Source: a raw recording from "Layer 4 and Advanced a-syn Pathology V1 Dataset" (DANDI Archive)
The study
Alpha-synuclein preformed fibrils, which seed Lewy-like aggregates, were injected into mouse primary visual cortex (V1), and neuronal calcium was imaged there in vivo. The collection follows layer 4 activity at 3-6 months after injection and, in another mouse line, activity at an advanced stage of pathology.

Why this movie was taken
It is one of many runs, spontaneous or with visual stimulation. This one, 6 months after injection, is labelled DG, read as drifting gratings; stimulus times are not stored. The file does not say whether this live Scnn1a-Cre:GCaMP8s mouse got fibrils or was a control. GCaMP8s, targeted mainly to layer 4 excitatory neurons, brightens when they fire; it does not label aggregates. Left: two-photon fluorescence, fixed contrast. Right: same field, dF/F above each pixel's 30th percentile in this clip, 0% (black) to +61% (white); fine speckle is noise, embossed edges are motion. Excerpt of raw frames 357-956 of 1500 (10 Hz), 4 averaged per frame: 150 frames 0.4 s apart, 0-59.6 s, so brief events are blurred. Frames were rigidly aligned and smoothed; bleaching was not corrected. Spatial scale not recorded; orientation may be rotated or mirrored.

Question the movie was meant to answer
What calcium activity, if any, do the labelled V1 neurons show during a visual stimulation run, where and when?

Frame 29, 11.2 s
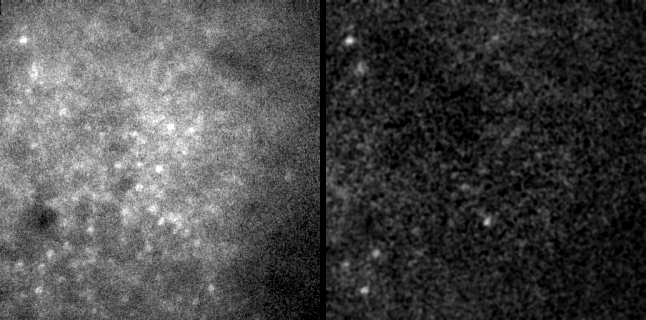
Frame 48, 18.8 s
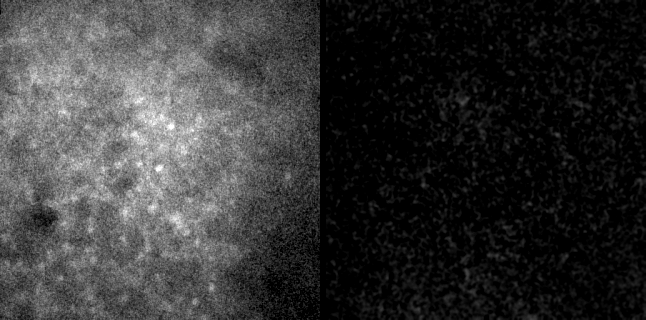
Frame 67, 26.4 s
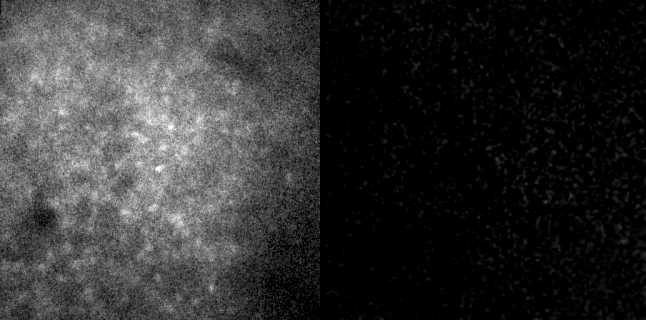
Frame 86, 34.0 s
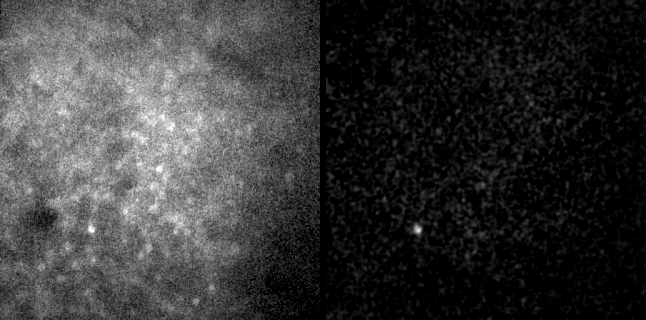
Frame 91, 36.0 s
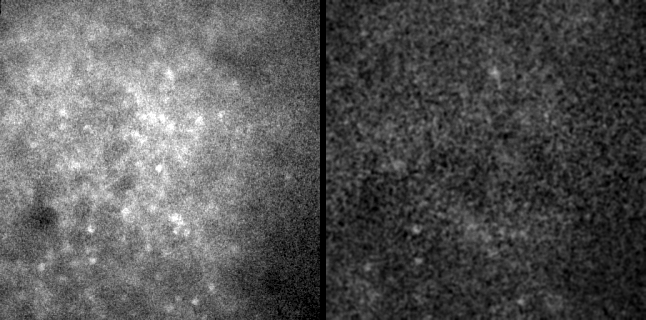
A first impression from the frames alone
The recurring group of layer 4 sites appears to fire a third time, each time after tissue displacement. The notes report two episodes (10-11 s and 47-48 s). At 59.6 s (frame 150), the corner site's neighbour, the lower-cluster site and a weak site beyond the lower cluster light up again at matching positions. The corner site itself is not clearly included. A site above the cluster also seems shared between 10.0 and 59.6 s. All three episodes come during or shortly after displacement (8.4-9.6, 44.8-46.8, 59.2-59.6 s). That makes a movement- or arousal-gated ensemble likelier than a fixed place in the stimulus order. A reproducible depth shift exposing the same cells is the main rival. It is weaker for the first two episodes, because sites then outlast the displacement.

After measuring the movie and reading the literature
Same few visual-cortex cells light up together repeatedly
Four scattered cells in a mouse's visual cortex brightened together twice in one minute, and three of them brightened again as the clip ended. Whether a visual stimulus or the animal's movement set them off cannot be told from this movie.

The test that would name a cause cannot be run: stimulus times, running and pupil are not stored. What can be shown is narrower than the first reader's claim.

A small group of sites recurs. Four of four core sites brighten together at about 9-12 s and 46-49 s, with slow decays and quiet baselines between; three of four cross threshold again as the clip ends. Strong sites match to about a pixel. The first two patterns correlate at 0.56 (p=0.004). The third resembles them only through shared sites: three sites in three windows is unusual (p=0.007), but whole-pattern correlations are not significant (p=0.12, 0.36), a best-pair search gives p=0.10, and most of its brightest cells are new.

The link with movement is partial. Shifts of 3 px or more occur in four clusters. Two of three onsets follow one within 1.2 s (p=0.033), but this weakens to p=0.13 within 4 s. In the third episode the cells start about three frames before the large shift, and the shift at frame 96 recruits none. Twelve shifts in four other movies give mixed results.

A stimulus account is also open. A 4.0 s whole-field rhythm is present in four of four grating movies and neither of two spontaneous ones, and I infer it is the grating cycle. The group responds in 3 of 15 cycles. Against this, the onsets' alignment to the cycle is no better than chance (p=0.25), and many other periods align them equally. I put stimulus drive at 45%, movement or arousal gating at 33%, an endogenous ensemble at 12%; mixtures are possible.

Could processing have produced it? Four-frame averaging blurs onsets to 0.4 s, so order within an episode is unreliable, and the 60 s excerpt cuts the third episode off. Rigid alignment pads borders, but all core sites lie inside the padding. The display baseline can exaggerate whole-field changes; local neuropil division removes these and the sites remain. A single plane cannot exclude depth change outright. A common change of 10% of static texture would have given an off-site correlation of 0.13, against 0.05 observed for the first two episodes; a slight common change (0.09, first and third) exceeds the null.

The group could not be retested: the mouse's other 6-month grating run shows different cells. Recurring V1 groups during gratings are known in layer 2/3 (PMC8376248), and layer 4 locomotion responses are known (PMC5030095). What is left is one small layer 4 example. Treatment is unknown, so it says nothing about fibrils. Stimulus order and running speed over all 1500 frames would decide it.

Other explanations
MOVEMENT- OR AROUSAL-GATED GROUP, about 33%. For: 2 of 3 onsets within 1.2 s after a shift of 3 px or more, p=0.033 (the window was my choice; p=0.047 within 2 s, 0.13 within 4 s). Against: 1 of 4 shift clusters recruits none; in C the cells lead the large shift (a smaller or unseen movement could still come first); mixed results in 12 shifts elsewhere. Brain shift is a poor proxy for arousal. Stimulus drive plus state gain would satisfy both readings.
ENDOGENOUS ENSEMBLE, about 12%. For: recurrence with changing membership, and no significant phase alignment. Against: nothing decisive.
DEPTH SHIFT EXPOSING THE SAME CELLS, about 6%. Against: transients outlast the shifts; a 4 px shift at frame 96 lights none; frame-to-reference correlation stays 0.82-0.87. Sensitivity control: adding a common change worth 10% of static texture raises A-B off-site correlation to 0.13, 20% to 0.31; the observed value is 0.05. For: A-B 0.05 and A-C 0.09 lie at or above the all-pair null (95th percentile 0.042, maximum 0.06), and texture gain falls to 0.88-0.95 early in episodes, so a small common change exists, from focus or neuropil.
CHANCE OVERLAP, about 4% for A-B; not excluded for C taken alone.

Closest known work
NEAREST, PMC8376248 (opened, passages): ensembles recurring in mouse V1 layer 2/3 in spontaneous activity and during repeated drifting gratings. Same: recurring coactive V1 group during gratings. Differs: layer 2/3, known stimulus times, locomotion recorded. Left as new: one small example in layer 4 of a fibril-study mouse whose treatment is unknown, not a new phenomenon.
PMC5030095 (opened, passages): layer 4 V1 locomotion responses were similar to layer 2/3; excitatory cells were largely non-responsive in darkness. Same: layer and state question. Differs: behaviour measured, no recurring group.
PMC8643497 (opened, passages): fibril-seeded mice show higher pairwise correlation during whisking, somatosensory layer 2/3. Same: fibrils, movement-linked synchrony. Differs: area, layer, treatment known.
PMC11015011 (not opened, abstract): stimulus ensembles in awake mouse visual cortex.
PMC6971207 (not opened, abstract): layer 4 excitatory responses to gratings over days.
PMC7318612 (not opened, abstract): axial-motion artefacts.

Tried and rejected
Skimage block registration returned NaN; replaced by normalised cross-correlation. Post-alignment residuals (under 0.7 px) and an edge-darkness test missed displacements visible by eye; the applied shift was recovered from replicated border pixels instead. Matching cells in the same mouse's second DG run failed. Trial-lag search found no stimulus order; it also did not flag A, B and C, so it lacks power. My first reading gave stimulus drive 55-60% from similar cycle positions; the phase test (p=0.25) withdrew that support.

